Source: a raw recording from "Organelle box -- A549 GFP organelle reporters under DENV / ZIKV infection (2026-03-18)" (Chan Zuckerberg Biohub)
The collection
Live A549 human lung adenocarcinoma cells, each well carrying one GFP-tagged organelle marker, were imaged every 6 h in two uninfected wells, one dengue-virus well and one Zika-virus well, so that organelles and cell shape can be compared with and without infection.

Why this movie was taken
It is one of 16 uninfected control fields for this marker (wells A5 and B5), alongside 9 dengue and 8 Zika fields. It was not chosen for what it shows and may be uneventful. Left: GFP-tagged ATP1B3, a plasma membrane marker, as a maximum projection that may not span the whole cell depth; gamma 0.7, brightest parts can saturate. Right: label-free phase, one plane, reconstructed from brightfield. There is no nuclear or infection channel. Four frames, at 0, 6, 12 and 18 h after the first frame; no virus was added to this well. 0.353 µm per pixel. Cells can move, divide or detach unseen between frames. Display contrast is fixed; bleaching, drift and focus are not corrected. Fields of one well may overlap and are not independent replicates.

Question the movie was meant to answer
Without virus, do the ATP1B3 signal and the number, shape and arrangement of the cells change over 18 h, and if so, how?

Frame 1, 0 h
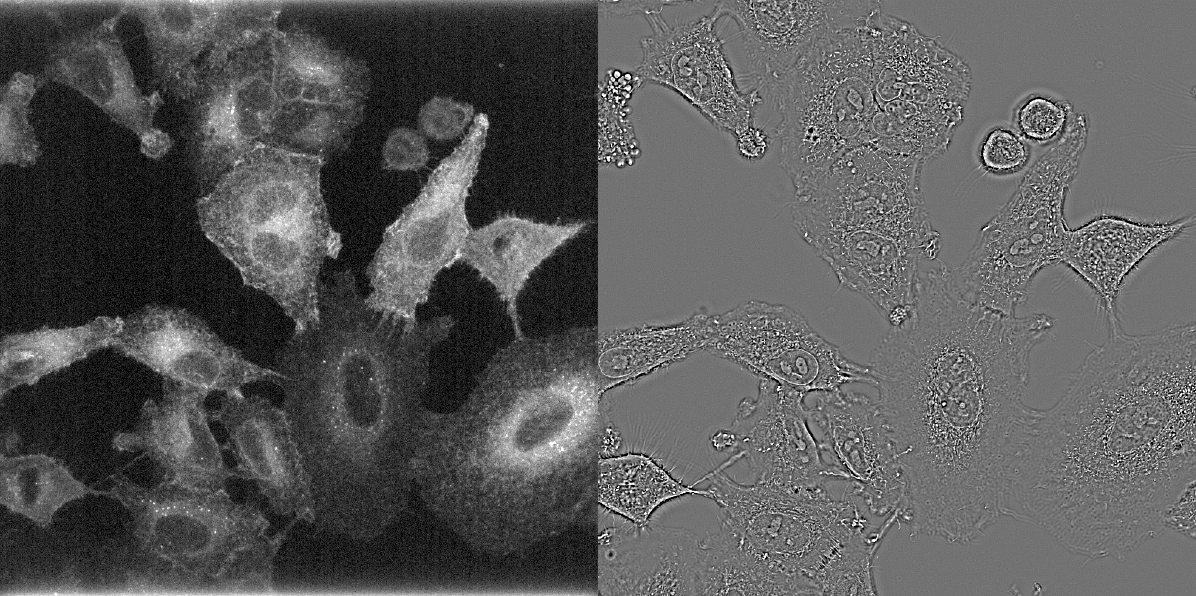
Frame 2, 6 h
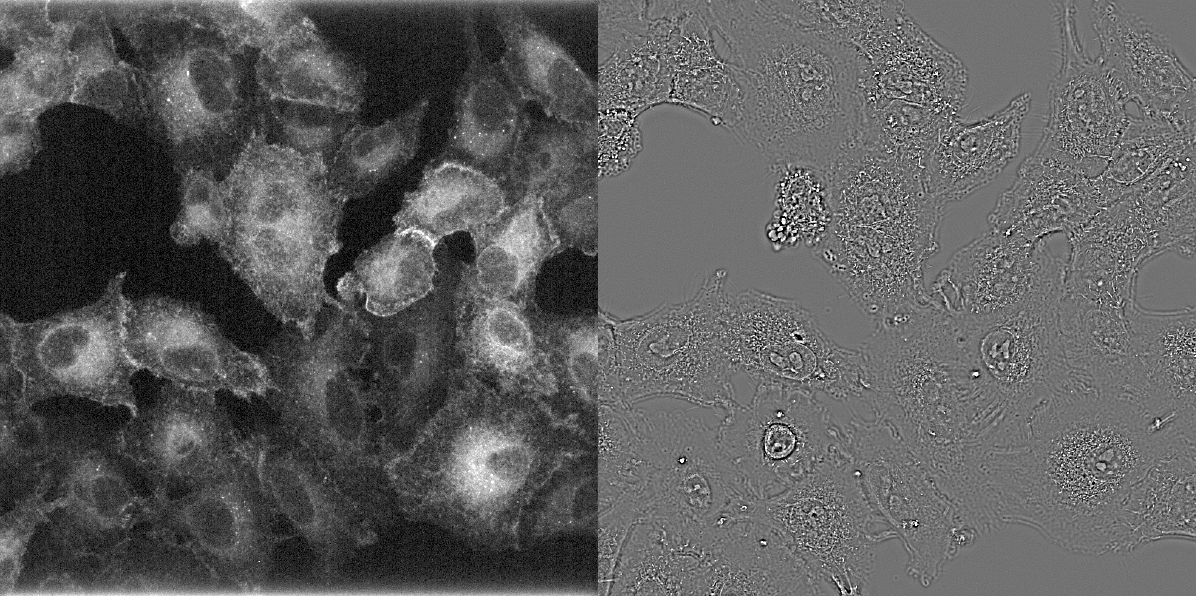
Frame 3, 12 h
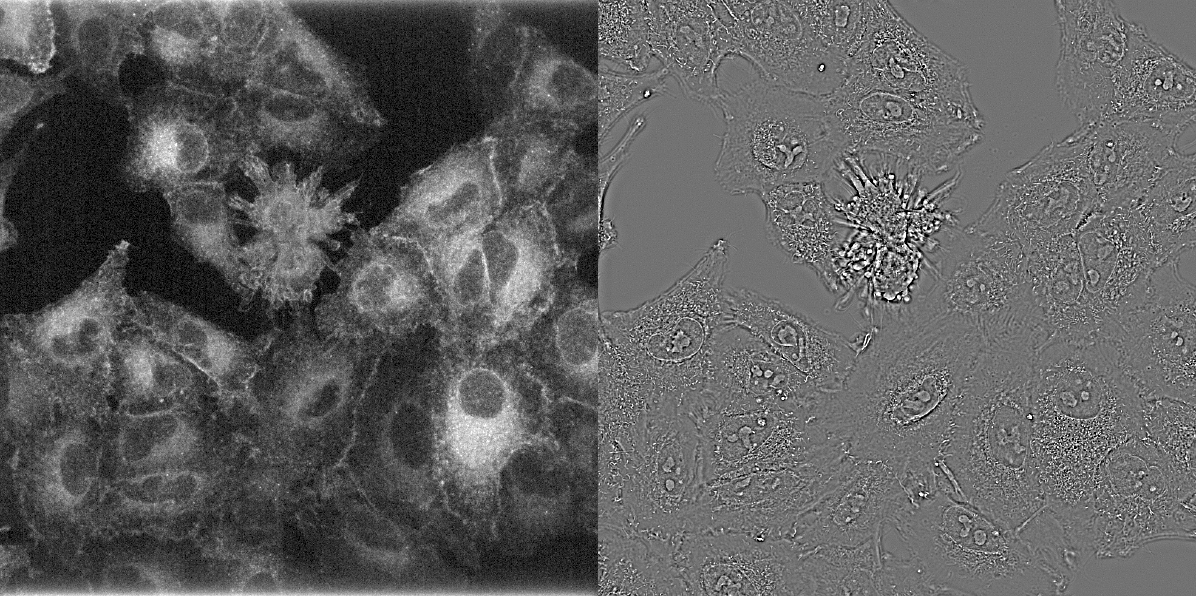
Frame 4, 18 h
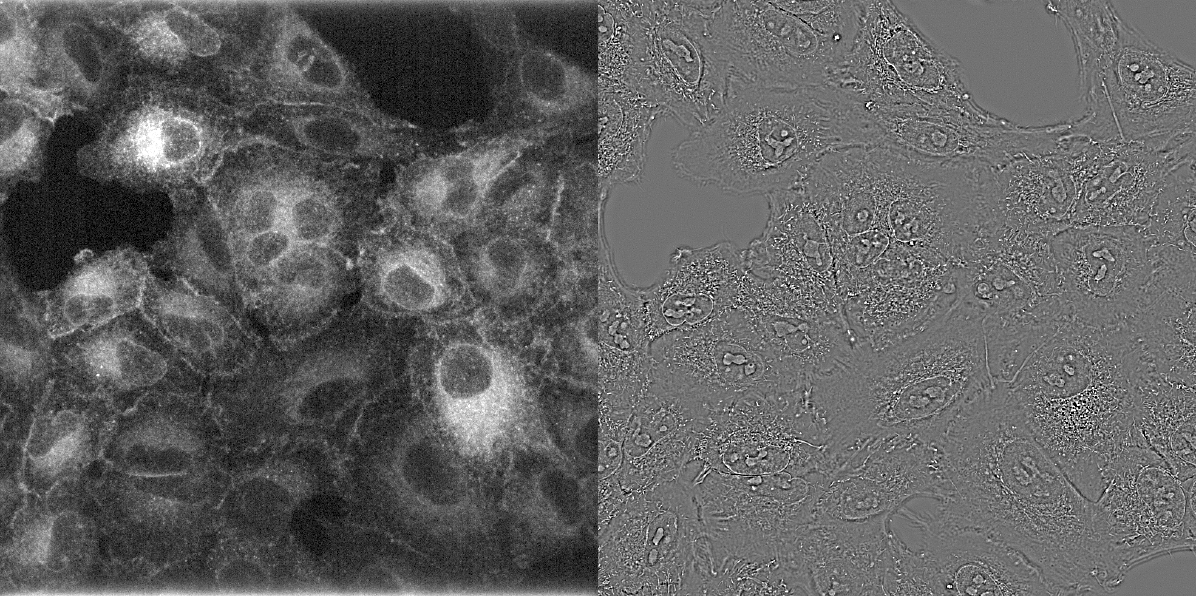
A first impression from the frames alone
A probably binucleate cell contracts, then respreads as an area with about four nuclei of unequal size. Frames: two nuclei share one perinuclear pool with no ATP1B3 border at 0 and 6 h. At 12 h the cell is two blebbed lobes joined at a waist. At 18 h three nuclei surround a common pool, and a fourth is partly set off by a line of pump. The lower-left nucleus of the group looks smaller than the others. Inference: a binucleate cell may have replicated its DNA, segregated its chromosomes and cleaved only partly. Unequal nuclei would fit uneven or multipolar segregation. If so, whole-genome doubling continues in an uninfected culture, so multinucleation here cannot be read as virus-induced fusion. Overlapping daughters or a neighbour that joined the area remain possible.

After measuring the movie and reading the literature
A two-nucleus cell is replaced by four nuclei
In an uninfected dish, one lung cancer cell that seemed to have two nuclei pulled in as if dividing and six hours later was replaced by four nuclei, but whether any of those nuclei still share a cell cannot be settled from these pictures.

First, what could not be tested. There is no DNA or spindle label, no z-section and no frame between the 6 h steps, so mitosis, ploidy and shared cytoplasm are inferred. The border test also came out weak: on 15 pairs judged separate by eye it found a line in 9 and missed 6. A missing line therefore cannot prove one shared cell.

What is seen is one sequence, in 1 of 1 cell followed. At 0 and 6 h two nuclei of about 180-200 µm2 lie in one outline with a shared bright pool and no detected line. At 12 h the cell has pulled in, with blebs and retraction fibres, and its outline narrows from about 100 px to 54 px at a waist. A third lobe is visible in phase only by eye, and the bright-ridge test detected neither furrow. At 18 h four nuclei of about 104-176 µm2 lie there. The four neighbours checked remain, so a newcomer is unlikely, and mitosis is the best reading (about 0.8).

How it was partitioned is less certain. Three of five nuclear pairs at 18 h show a line and two do not. One line, between the upper right and lower nuclei, runs to the cell edge and matches a known sister border (0.0585 against 0.0593), so the lower nucleus is probably in its own cell. The other two lines follow the rim of the lower left nucleus and may be nuclear envelope. The upper two nuclei show no line and may share a daughter. Given the miss rate, at least one multinucleate daughter is about even odds, and four nuclei in one cytoplasm is unlikely (0.07). Two cells dividing normally from the start cannot be excluded (0.2).

Unequal segregation is not shown: the lower left nucleus is not resolved from the upper left one, and area is not DNA content.

Could the display make this? The GFP is a maximum projection that may not span the cell, so overlapping cells can look joined and borders can vanish; this bears directly on the partition. It does not explain the doubled nuclear count, as the nuclei are also visible in phase. Gamma was inverted for profiles, saturation is at most 0.13%, and no frames repeat.

No other opened movie shows the sequence (0 of 5, by eye). The record does not mention it. The nearest paper opened, PMC4891019, shows multinucleated lung cancer cells dividing several ways and fusing back after chrysotile; PMC13325660 reports spontaneous multipolar mitosis with polyploid progeny in MCF10A. What is left is one unproven A549 instance. It is a reason to count multinucleate cells in controls before blaming virus; it does not show how common they are. The archive's 3D stacks could settle the 18 h borders.

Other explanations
These overlap and need not sum to 1.
1. Complete division into separate cells that abut or overlap in projection (0.4). For: 6 of 15 separate pairs show no detectable line. In uninfected2_1, three bodies at 0 h were three closely placed nuclei at 6 h and well apart at 12 h. Against: broad UL-UR pool.
2. Two apposed cells at the start, both dividing normally (0.2). For: the miss rate; sister borders can be faint. Against: one outline and one pool at 0 and 6 h.
3. A neighbour supplied a nucleus (0.08). Against: the four neighbours checked remain. No nucleus was tracked between frames.
4. Blebbing and retraction without division (0.05). For: a two-nucleus body in the DENV field blebbed in all four frames without dividing, so blebbing alone is not mitosis. Against: the nuclear count doubled.
5. Multipolar or uneven segregation as the cause of unequal nuclei: untested. Area is not DNA content, LL is not resolved from UL, and the third lobe is by eye.

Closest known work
Nearest, PMC4891019 (passages opened): time-lapse of LC-HK2 cells; a multinucleated cell divided into 4 daughters that fused before cytokinesis into one multinucleated cell, and a binucleated cell entered multipolar mitosis and divided into two. In RPE-1 a multipolar telophase made three cells, two of which fused. Same kind of event; differs in chrysotile treatment, chromatin label in LC-HK2 and frames that follow the division.
PMC5355243 (passages opened): HBEC and MeT5A; binucleate daughters from failed cytokinesis of binucleate cells and from incomplete multipolar mitosis; 0.92% binucleation in untreated mononucleate HBEC. Differs in asbestos and cell lines.
PMC13325660 (passages opened): spontaneous multipolar, mostly tripolar, mitosis in MCF10A at about 1-2%, with polyploid progeny. Spontaneous; different cells.
PMC3208627 (passages opened): 86-91% of induced binucleate cancer cells in three lines entered mitosis.
PMC6721694 (passages opened): polyploid cells from cytokinesis failure or fusion more often divide multipolarly; heat stress.
PMC11287020 (passages opened): bipolar or multipolar division after genome doubling varies among lines; the word A549 was not matched.
PMC6199859 (passages opened): polynucleated giant A549 cells with staurosporine, a significant fraction reported in treated but not untreated cultures.
PMC2289843 (abstract seen in a check, passages): near-random segregation in multipolar mitoses.
Left as new: at most one spontaneous A549 instance, unproven.

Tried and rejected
Peak height in line profiles did not separate plasma membrane from nuclear envelope. The bright-ridge test failed to find the 12 h furrows, so a silhouette width was used for the waist instead. Calibrating the border test on 15 pairs gave 9 detections and 6 misses; the pairs were chosen by eye and partly because they looked separate, so 9 of 15 is a rough figure. I withdrew my earlier statement that the ZIKV pair was a persistent two-nucleus body: its two nuclei lie together at 0 and 6 h, but by 12 h the likely pair lies apart, and they were not tracked. The DENV body shows a line between its two nuclei (0.059 against 0.053), so it may be two cells. LL as the smallest nucleus was not kept as firm.

